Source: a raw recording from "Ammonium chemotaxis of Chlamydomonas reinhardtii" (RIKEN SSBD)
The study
A Petri dish assay of ammonium chemotaxis in this swimming green alga. Wild-type strains, motility, phototaxis and ammonium-transport mutants and AGG1 transgenic lines were photographed over about 24 h.

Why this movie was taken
It is one of several recordings of CC-124, a lab wild type carrying agg1-. Six dishes of live cells are seen from above, 2 rows of 3. Bottom row: agarose blocks at top and bottom; by the published protocol one holds 21 mM NH4Cl and one none, but which is unmarked. Top row: no blocks, treatment unrecorded (possibly a parallel phototaxis assay under one-sided light). Differences between columns are unrecorded. The protocol uses ammonium-free liquid about 2 mm deep, 10^6 cells/ml and even white light. Green is the cells' own pigment and reflects local density, by movement or growth; single cells are not resolved. Frames 1, 2, 3, 5 and 9 are photos at 0.0 (setup), 3.1, 6.3, 12.3 and 24.4 h; the others are black. About 300 µm/pixel, estimated. Dishes were cropped, rescaled and tiled, so small shifts remain; exposure, tint and glare vary.

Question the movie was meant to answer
Does the distribution of CC-124 cells change in dishes with an ammonium gradient, and if so when and where, and what happens in the dishes without blocks?

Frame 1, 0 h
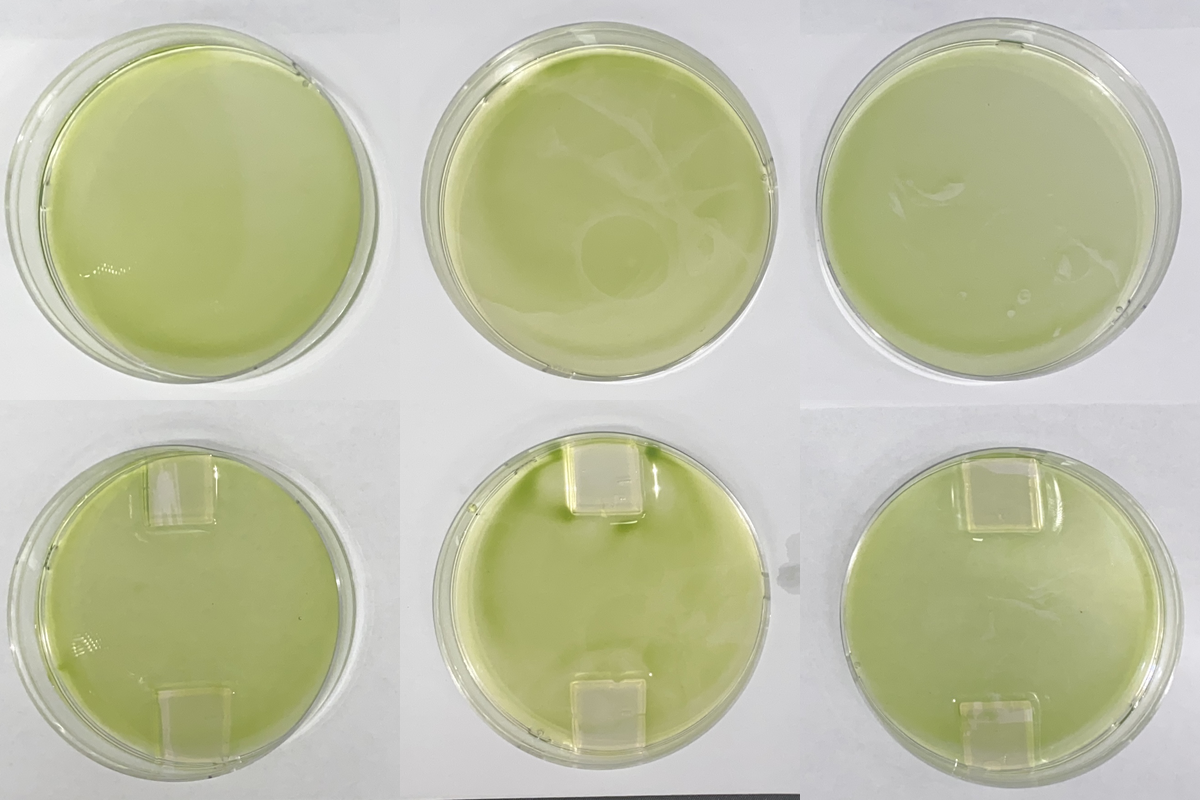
Each dish holds a shallow suspension of *Chlamydomonas*, single cells that pull themselves forward at roughly 100 µm/s by beating two flagella. An eyespot and channelrhodopsins let them steer by light, and in other work agg1- strains such as CC-124 typically swim away from it. Ammonium is their preferred nitrogen source, taken up through AMT transporters, and vegetative cells are known to swim up its gradient. In the block dishes, ammonium should diffuse from one agarose block, spreading only millimetres to a couple of centimetres over hours to a day. The slowly growing gradient, rather than swimming speed, probably limits how far the attraction reaches. The block without ammonium controls for the agarose itself, and the dishes without blocks show how cells redistribute without that source.

At setup, chlorophyll shows cells spread almost evenly in the left and right block dishes, with no convincing accumulation at either block. The middle block dish is already patchy: dense cell clouds flank its upper block, and the margin is depleted. The middle dish without blocks is also uneven, denser along its upper edge, so ammonium alone cannot explain such patterns. Pouring, block placement, or earlier swimming by light or crowding are possible causes, and later changes there must be judged against this uneven start.

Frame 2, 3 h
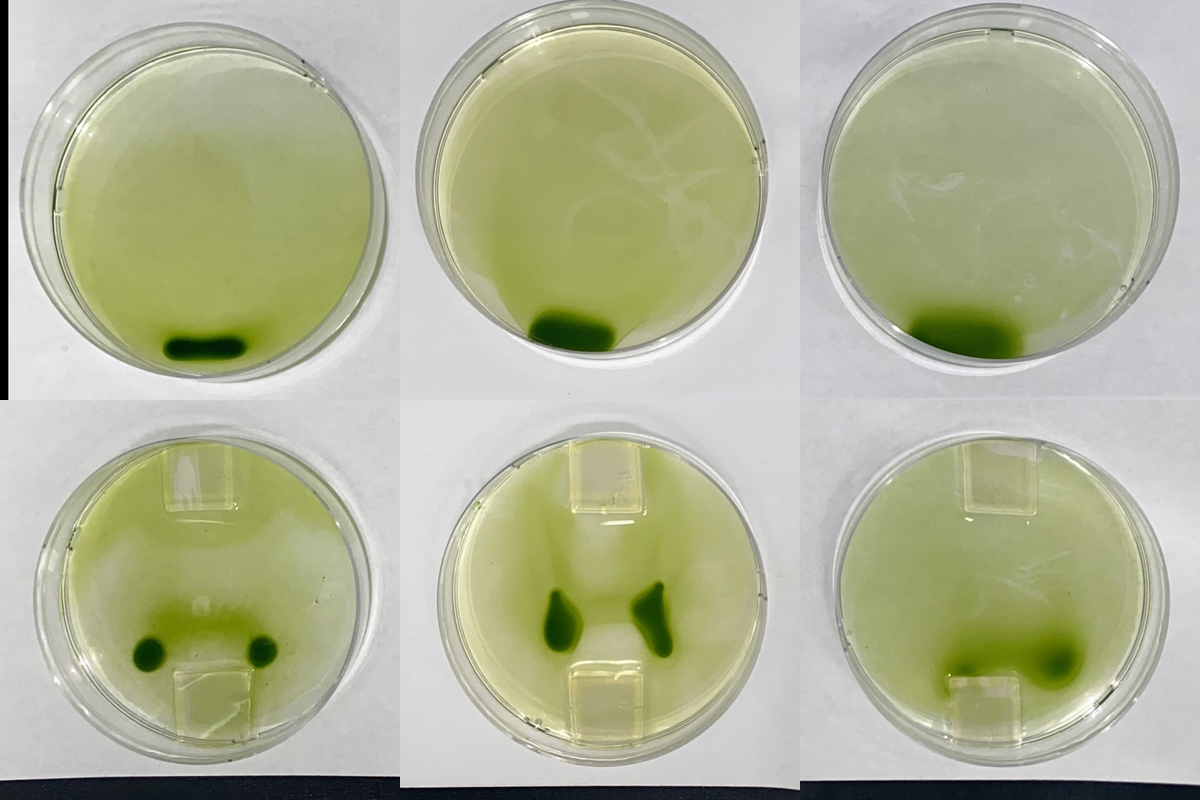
Within three hours, CC-124 cells have swum out of parts of the suspension and packed into dense aggregates. Growth is too slow to explain this. Clearing is still local: much of the remaining liquid is about as dense as at setup, so most dishes are only partway through collecting their cells.

All three dishes without blocks now have one compact mass near the same wall, and the left one is thinning at the opposite wall, so a directional cue other than an ammonium block is acting. One-sided light, sensed through the eyespot, is the likeliest cue, but its direction is unrecorded.

The block dishes share this bias toward the lower block, but there the cells form two masses off its corners, blurred and unequal in the right dish. In the left dish the population has already split: a zone somewhat denser than at setup surrounds the upper block, and a paler arc separates it from the cells gathering near the lower one. In the middle dish, the clouds beside the upper block have given way to faint trails leading to the masses, and a pale gap separates the cells from the lower block. Cells thus behave differently with blocks, perhaps through ammonium, altered light or flow, but the rows may also differ in treatment, and attraction to ammonium is unproven. My earlier suggestion that ammonium diffusion limits the reach does not cover this dish-wide gathering.

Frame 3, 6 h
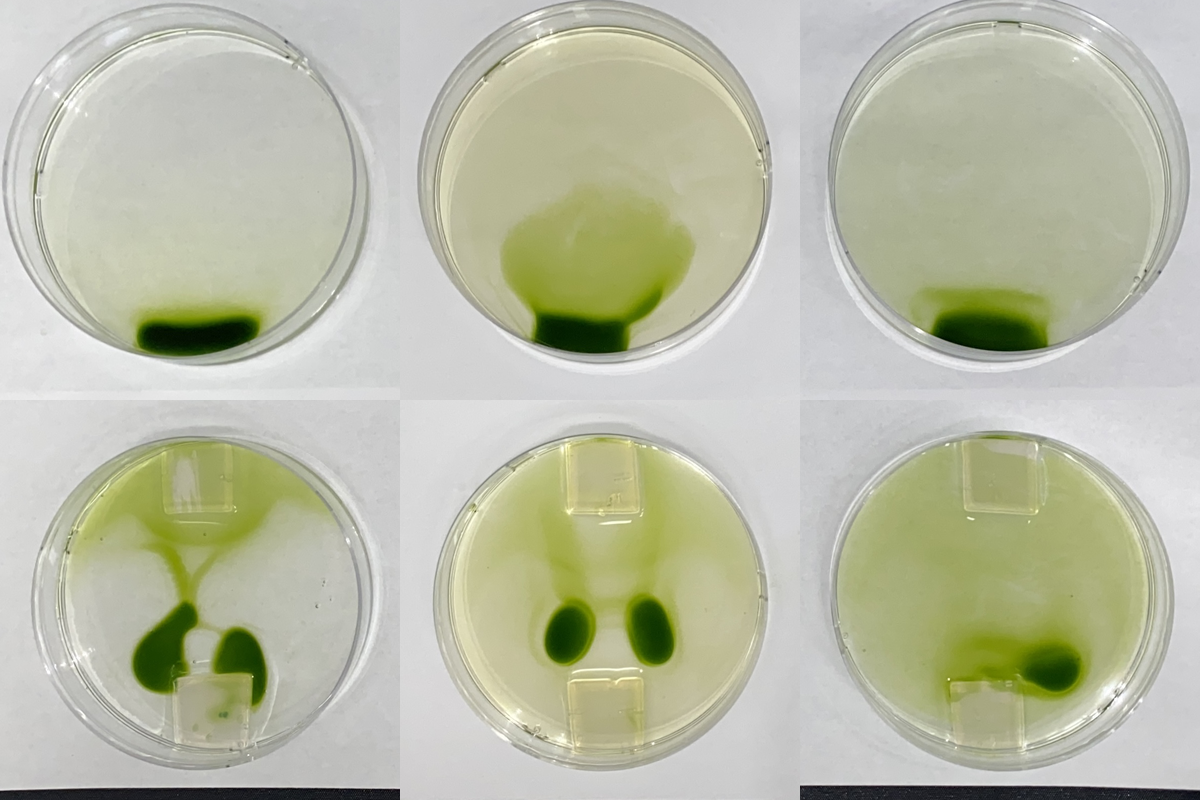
Cells without blocks keep gathering at the same wall, and the left dish is now almost cleared, its mass wider and against the edge. This fits sustained directional swimming, probably negative phototaxis. In the middle dish, cells not yet packed into the mass form a thin, sharp-edged lobe joined to it. The lobe is only about as dense as that area was at 3 h, while the liquid around it has cleared, so it is most simply the last of the suspension being drawn in, not cells spreading back out. So coherent an edge suggests that density-driven flow (bioconvection) helps carry them. In the right dish the mass has pulled away from a faint band of cells left behind it.

Block dishes behave differently. In the left one, the masses swell against the lower block's corners, and a Y-shaped stream joins one to the population still surrounding the upper block, while the flanks have cleared. The middle dish's masses have rounded and still stand a few millimetres short of the lower block. The right dish keeps many dispersed cells, and one mass now dominates.

The left dish's upper population could be held by ammonium, which should have diffused only about a centimetre, but shading or trapped flow could also retain it. The streams show traffic or flow, but not its direction.

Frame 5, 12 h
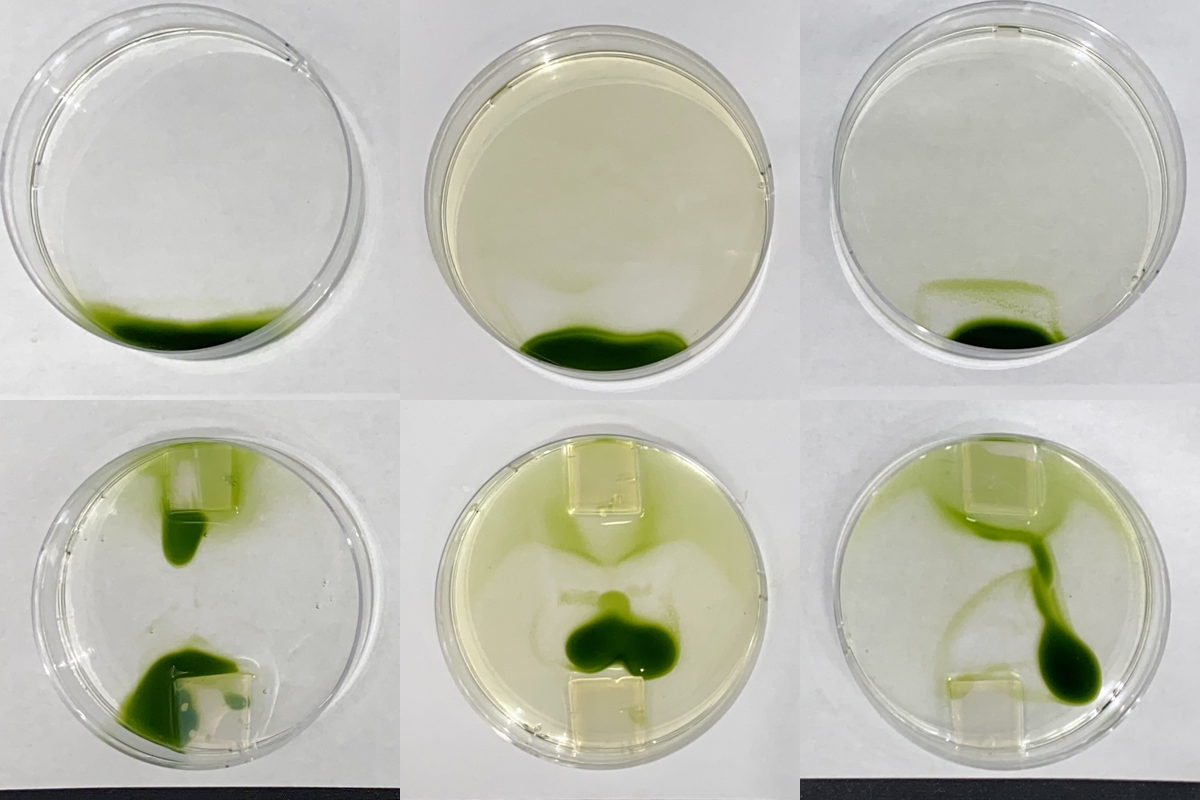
Without blocks, the cells have almost completely abandoned the open liquid for the same wall, so the directional cue still dominates. The middle dish's lobe is gone and its wall mass larger, as expected if those cells were the last to be collected. In the right dish a faint rectangular rim remains, grainy on its inner side, probably cells left settled or stuck by their flagella. Similar pale traces mark where masses stood earlier in the middle and right block dishes.

With blocks, the division of the population sharpens. In the left dish the Y-shaped stream is gone: the lower masses have fused against the lower block and reached the wall beside it, while other cells have packed into a dense tongue at the upper block. The right dish has newly resolved into an upper population connected by a stream to a mass beside the lower block. The middle dish's masses have fused and now almost touch the lower block.

Cells persist around every upper block while dishes without blocks clear, so the block, or another difference between the rows, seems to counter the wallward pull. Ammonium is a candidate, but shading or trapped flow could do it too, and the middle dish's pale wedge directly beyond that block does not suit simple attraction.

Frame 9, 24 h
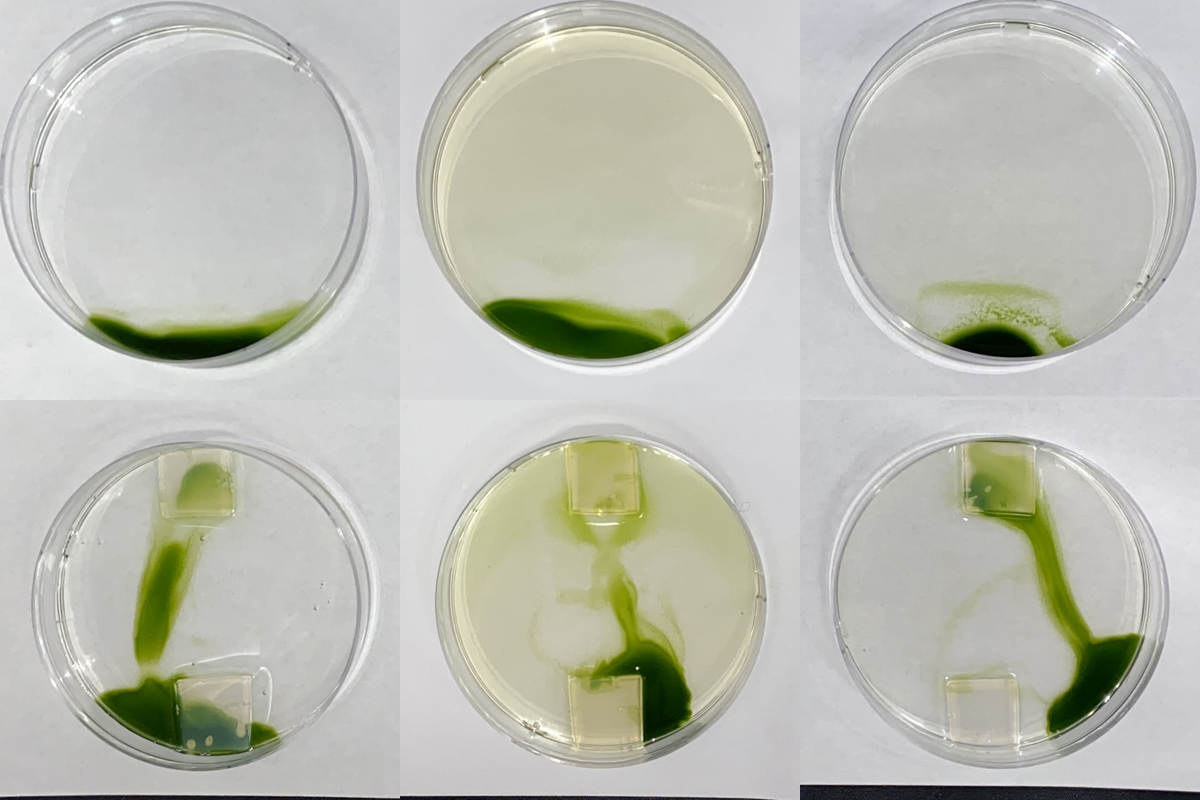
CC-124 cells are still being drawn to the same wall, and in the block dishes more of them now reach it. The middle dish's mass has slipped around one side of the lower block to the wall, and the right dish's has also pressed against the wall. That block therefore looks more like an obstacle on their route than a destination, though the left dish's cells also lie under or over it.

The upper populations are now linked to these masses in all three dishes. The left tongue has largely left its block and stretched toward the lower mass, while the right dish's margins have emptied into a stream and a patch at the block. Weakening retention, perhaps as ammonium spreads or is consumed, or density-driven flow could explain this; still images cannot give net traffic.

Without blocks, cells remain walled, though the middle mass has spread sideways. Wallward movement, probably phototaxis, thus dominates from 3 h; upper-block retention is compatible with ammonium attraction but does not prove it.

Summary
CC-124 cells swim with two flagella, steering by light through the eyespot and, in other work, by ammonium. Here a strong common cue dominated, probably one-sided light acting on an agg1- strain, which is known to be negatively phototactic [PMC8309459]. An almost even suspension (0 h; both middle dishes already patchy) had partly gathered by 3 h into dense masses, far too fast for growth. Without blocks, cells packed at one wall and nearly cleared the liquid by 12 h; the middle dish's 6 h lobe was most likely the last of its suspension being drawn in.

With blocks, cells first formed two masses beside the lower block, unequal in the right dish. Another population held around the upper block, already separating in the left dish at 3 h and present in all three at 12 h. The lower masses fused in the left and middle dishes by 12 h, and all three dishes had a mass at the wall by 24 h. By then streams largely bridged the two populations, and patches remained at the upper block in the left and right dishes. Two opposing influences fit this, but the one at the upper block is unidentified.

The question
Partly answered. The distribution of CC-124 clearly changes in the block dishes: paired masses near the lower block at 3 h, divided populations from 3 h (left) or 12 h (right), and linked ones at 24 h. Without blocks, cells gather at one wall from 3 h and stay there through 24 h, so the lower-block bias need not reflect ammonium. The population at the upper block is a candidate for ammonium attraction, because dishes without blocks clear the equivalent region by 12 h. It does not repeat reliably: in one other recording of CC-124 block dishes nearly all cells end around the lower block by about 14 h, and in another most gather in the upper half. Early paired masses recur in both. The ammonium block is unmarked, no dish has two blank blocks, light direction is unrecorded, the rows may differ in treatment, and replicates differ, so attraction is unproven.

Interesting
1. Streams with narrow necks join populations at 6, 12 and 24 h, and the last cells without a block gather as a sharp-edged lobe (6 h). Dense cell suspensions may be flowing collectively as well as swimming individually; in thin chambers, algae gathered by light drive convection rolls [PMC13014229]. Moderately sure; test with tracer beads, continuous time-lapse and immotile mutants.

2. A rectangular rim, first visible at 6 h, persists where the right no-block mass had lain, with grains inside it at 12 h that coarsen by 24 h. Cells may have stuck by their flagella, which is known to depend on blue light [PMC7759384], or clumped. Fairly sure they stopped swimming, unsure why; test by microscopy, rinsing and red light.

3. The left dish's tongue largely leaves the upper block between 12 and 24 h. In other work, nitrogen starvation plus blue light turns cells into gametes that lose ammonium chemotaxis [PMC4844308], so cells outside the ammonium may have stopped responding. Low confidence: the right dish still gains a patch there, and the gradient itself may fade. Test by adding fresh ammonium blocks to 24 h cells, measuring ammonium and assaying mating ability.

